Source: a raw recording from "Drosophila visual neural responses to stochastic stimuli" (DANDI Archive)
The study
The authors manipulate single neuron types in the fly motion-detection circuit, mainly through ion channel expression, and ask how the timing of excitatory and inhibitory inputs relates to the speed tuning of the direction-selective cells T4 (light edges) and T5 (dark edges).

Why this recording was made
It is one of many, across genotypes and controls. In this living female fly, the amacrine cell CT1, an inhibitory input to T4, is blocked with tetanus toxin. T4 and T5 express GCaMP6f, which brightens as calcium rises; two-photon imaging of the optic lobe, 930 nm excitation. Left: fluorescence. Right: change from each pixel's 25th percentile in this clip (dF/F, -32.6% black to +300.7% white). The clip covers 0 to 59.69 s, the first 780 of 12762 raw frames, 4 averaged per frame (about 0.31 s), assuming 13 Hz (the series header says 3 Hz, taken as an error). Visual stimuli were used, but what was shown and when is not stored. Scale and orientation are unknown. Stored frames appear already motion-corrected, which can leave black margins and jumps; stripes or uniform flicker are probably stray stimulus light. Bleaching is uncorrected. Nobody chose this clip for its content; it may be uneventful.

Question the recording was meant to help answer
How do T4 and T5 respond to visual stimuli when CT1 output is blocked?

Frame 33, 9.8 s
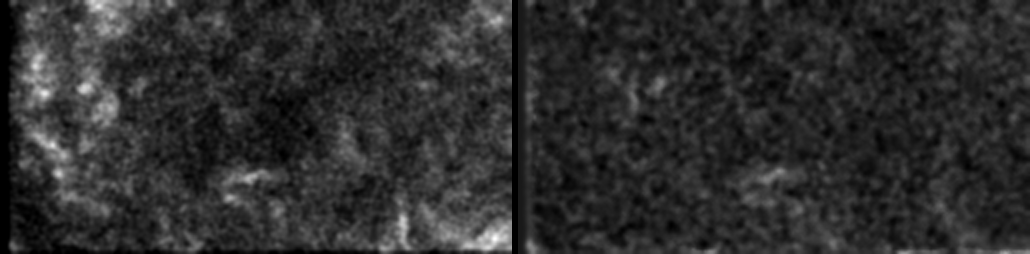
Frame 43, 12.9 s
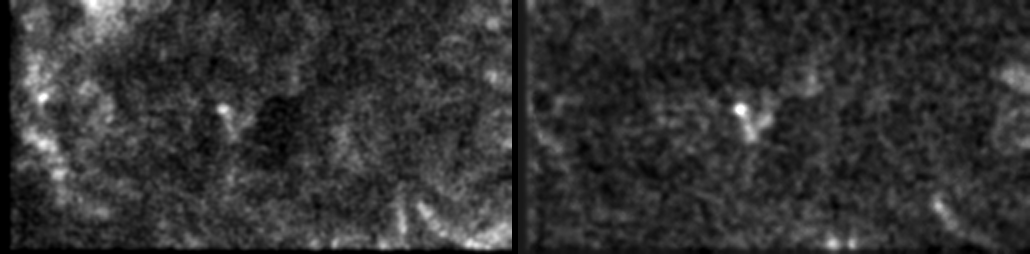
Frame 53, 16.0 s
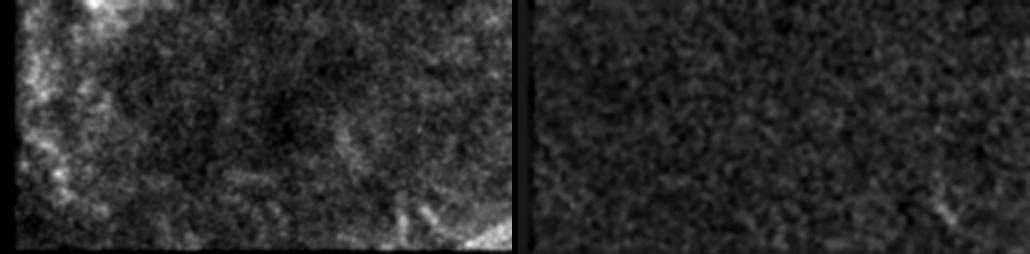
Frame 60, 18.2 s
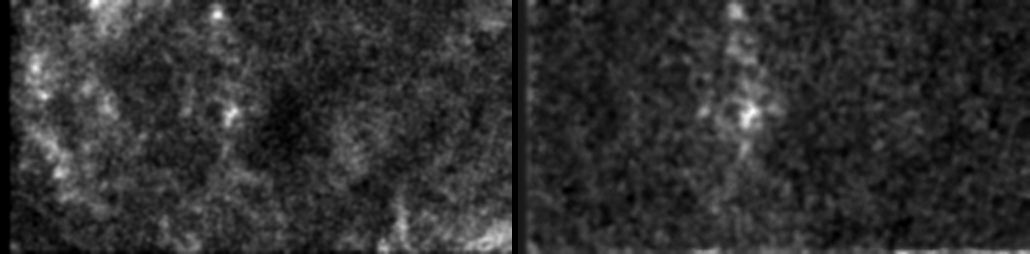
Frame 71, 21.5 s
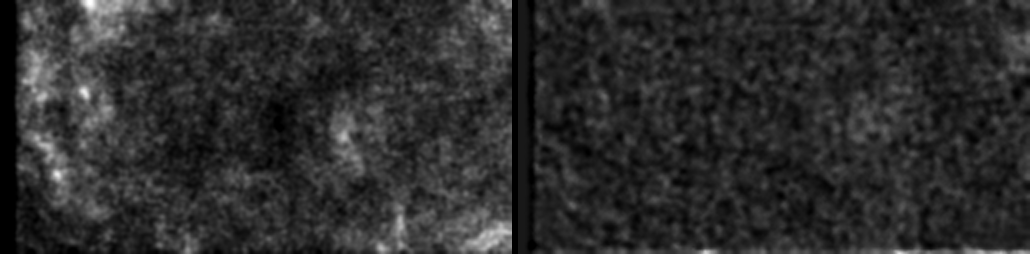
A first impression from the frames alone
Several separate sites seem to recur about 80 averaged frames (roughly 24 to 25 s) apart. Seen: the paired swellings rise at 8.9-9.5 s, 33.2-34.2 s and 57.8-58.2 s. Far-side patches near the field edge rise at 33.5 and 57.8-58.2 s, and a small far-side site rises at 8.3 s, though not at exactly the same spot. The branching cluster is active at 34.2 and 57.2-59.4 s. The curved corner neurite appears from 10.2 s and again from 34.8 s. The strip is active at 17.8-18.8 s and 43.7-44.0 s (about 25.5 s). Inference: a repeating stimulus sequence could leave this trace although its log is lost, and would offer a way to recover stimulus timing; a slow periodic focus shift would also recur. Caution: the match was found after the fact over only two intervals. The 0.6, 12.6 and 30.5 s bursts lack clear counterparts, the swellings also contribute at other times, and repeats near 28/49 s and 8.3/52.6 s do not fit.

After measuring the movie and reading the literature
A 24-second rhythm is shared across recordings
In one fly, 7 of 109 active spots lit up at two or more of three moments about 24 seconds apart, when background brightness in other flies' recordings also stepped up, so a repeating visual stimulus is the likely but untested cause; most spots did not repeat.

T4 and T5 cells report moving light and dark edges, so if an experiment repeats its stimulus, the same terminals should brighten at the same point of each repeat. The first reader noticed such a repeat of 24-25 s in one fly with CT1 output blocked, and guessed that a lost stimulus sequence caused it.

The evidence against comes first. Most activity does not repeat: 76 of 109 active sites are active at none of the three upward background steps, and overall activity is not concentrated there. Away from the named sites recurrence is slight (p=0.013 in the expected window, 0.35 over any lag), and event pairs are not significant. The strip beside the dark zone does not fit, and none of five other flies shows the site recurrence by autocorrelation.

A minority does recur. Seven of 109 sites are active at two or more of three steps whose times came mostly from other flies, against 1.5 by chance. One of the paired swellings peaks at 9.2, 33.5 and 57.8 s, a far-side patch at 8.6, 33.5 and 58.2 s, and a near-edge cluster at 34.2 and 59.1 s. Six of seven named sites have their best lag at 77-81 frames, but they were picked for this; motion explains at most 27% of their variance.

The stronger evidence is a signal the first reader did not use. The faint background rises and falls together across flies: each of six agrees with the mean of the other five (r 0.64-0.83). Four of six show a period near 79 frames, 24.3 s, on their own; this movie and 991 do not over any lag. In three of six, including this one, the step is nearly equal in dim and bright tissue, as added light would be; two are mixed and 536 goes against it. Five of six show dated steps, but these scatter by 1.5-5 s. The set includes Mi1 controls and a Mi4 knock-down, so blocking CT1 is not needed for the rhythm.

The best reading is a repeating stimulus of about 24 s begun at a similar time in each session, with some of its light reaching the detector and a few T4/T5 sites responding each cycle. The shared timing is seen; the stimulus as its cause is untested, since no log is stored and the stimulus pattern could not be recovered. Averaging and smoothing cannot make such a cycle, but a 60 s excerpt allows only two intervals. The nearest paper opened, PMC13211874, starts T4/T5 sessions with repeated edges, so the finding is ordinary. The source paper was not readable. What is left is an approximate clock for reusing these files.

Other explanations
(a) Chance matches chosen after the fact: cannot explain agreement between flies, but could explain much of the site list (any-lag p=0.35 without the named sites; total hits rank 0.30); about 35% for the local part. (b) Periodic focus or tissue shift: margin autocorrelation -0.04 at lag 78; motion explains 5-27% of site variance; the peak survives regression for swellings, neurite and far patch, but falls for the cluster (0.72 to 0.46) and small far site (0.33 to 0.20); axial shift is not measurable; about 5%. (c) Stray light itself lifting the sites: sites were measured against local surroundings and events are brief and local; about 3%. It does raise whole-frame dF/F. (d) Diffuse out-of-focus GCaMP signal as the background: possible in 590, 327 and 536; still tied to a shared clock. (e) Spontaneous periodic activity: does not explain common timing in separate flies; under 2%. (f) A laser or detector cycle tied to recording start: gain is disfavoured in 3 of 6 movies by additivity, an offset is not excluded; about 8%. (g) Projection, averaging or excerpting: this is a single plane, not a projection. Averaging 4 frames (0.31 s), smoothing and a fixed contrast cannot create a 24 s cycle; clipped pixels are few (zero 0-0.5%, saturated under 0.03%); left-panel intensities were used, so the percentile baseline is not involved. Taking only the first 60 s of about 980 s does limit the test to two intervals and can make chance repeats look periodic.

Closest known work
Nearest opened: PMC13211874 (passages): T4/T5 recordings always started with ON and OFF edges moving in four directions at 20 deg/s, for ROI selection. Same: repeated bright/dark edges at recording start are ordinary. Differs: another study; no 24 s cycle and no timing recovered from stray light in the passages read. Left as new: only the period of about 24 s and the approximate step times in these deposited files. PMC8371135 (opened by keyword): CT1 and T5 physiology; nothing on this in what was returned. PMC5582866 (not opened, abstract only): T4/T5 respond selectively to ON or OFF edges. PMC5097865 and PMC6405217 (tried as possible papers from the same group): not in the open collection. Searches on stimulus timing and light leak found no direct precedent, in titles and abstracts only.

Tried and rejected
Whole-map lag test, not significant in main (stopped before the last two movies). Event-pair permutation, not significant in main. Total events near upward steps, not raised. Main background rhythm alone over any lag, not significant; 991 shows no clear period by either background measure. 536 loses its rhythm when quiet rather than dark pixels are used, so its dark trace may be partly neural. Sweep direction at each step: gradients inconsistent and mostly of low R2. A local-map peak at 157-164 frames in four movies rests on about 30 frame pairs at the clip ends; no claim. First far-patch coordinates missed the patch, corrected from the event list. Checks failed from code errors.

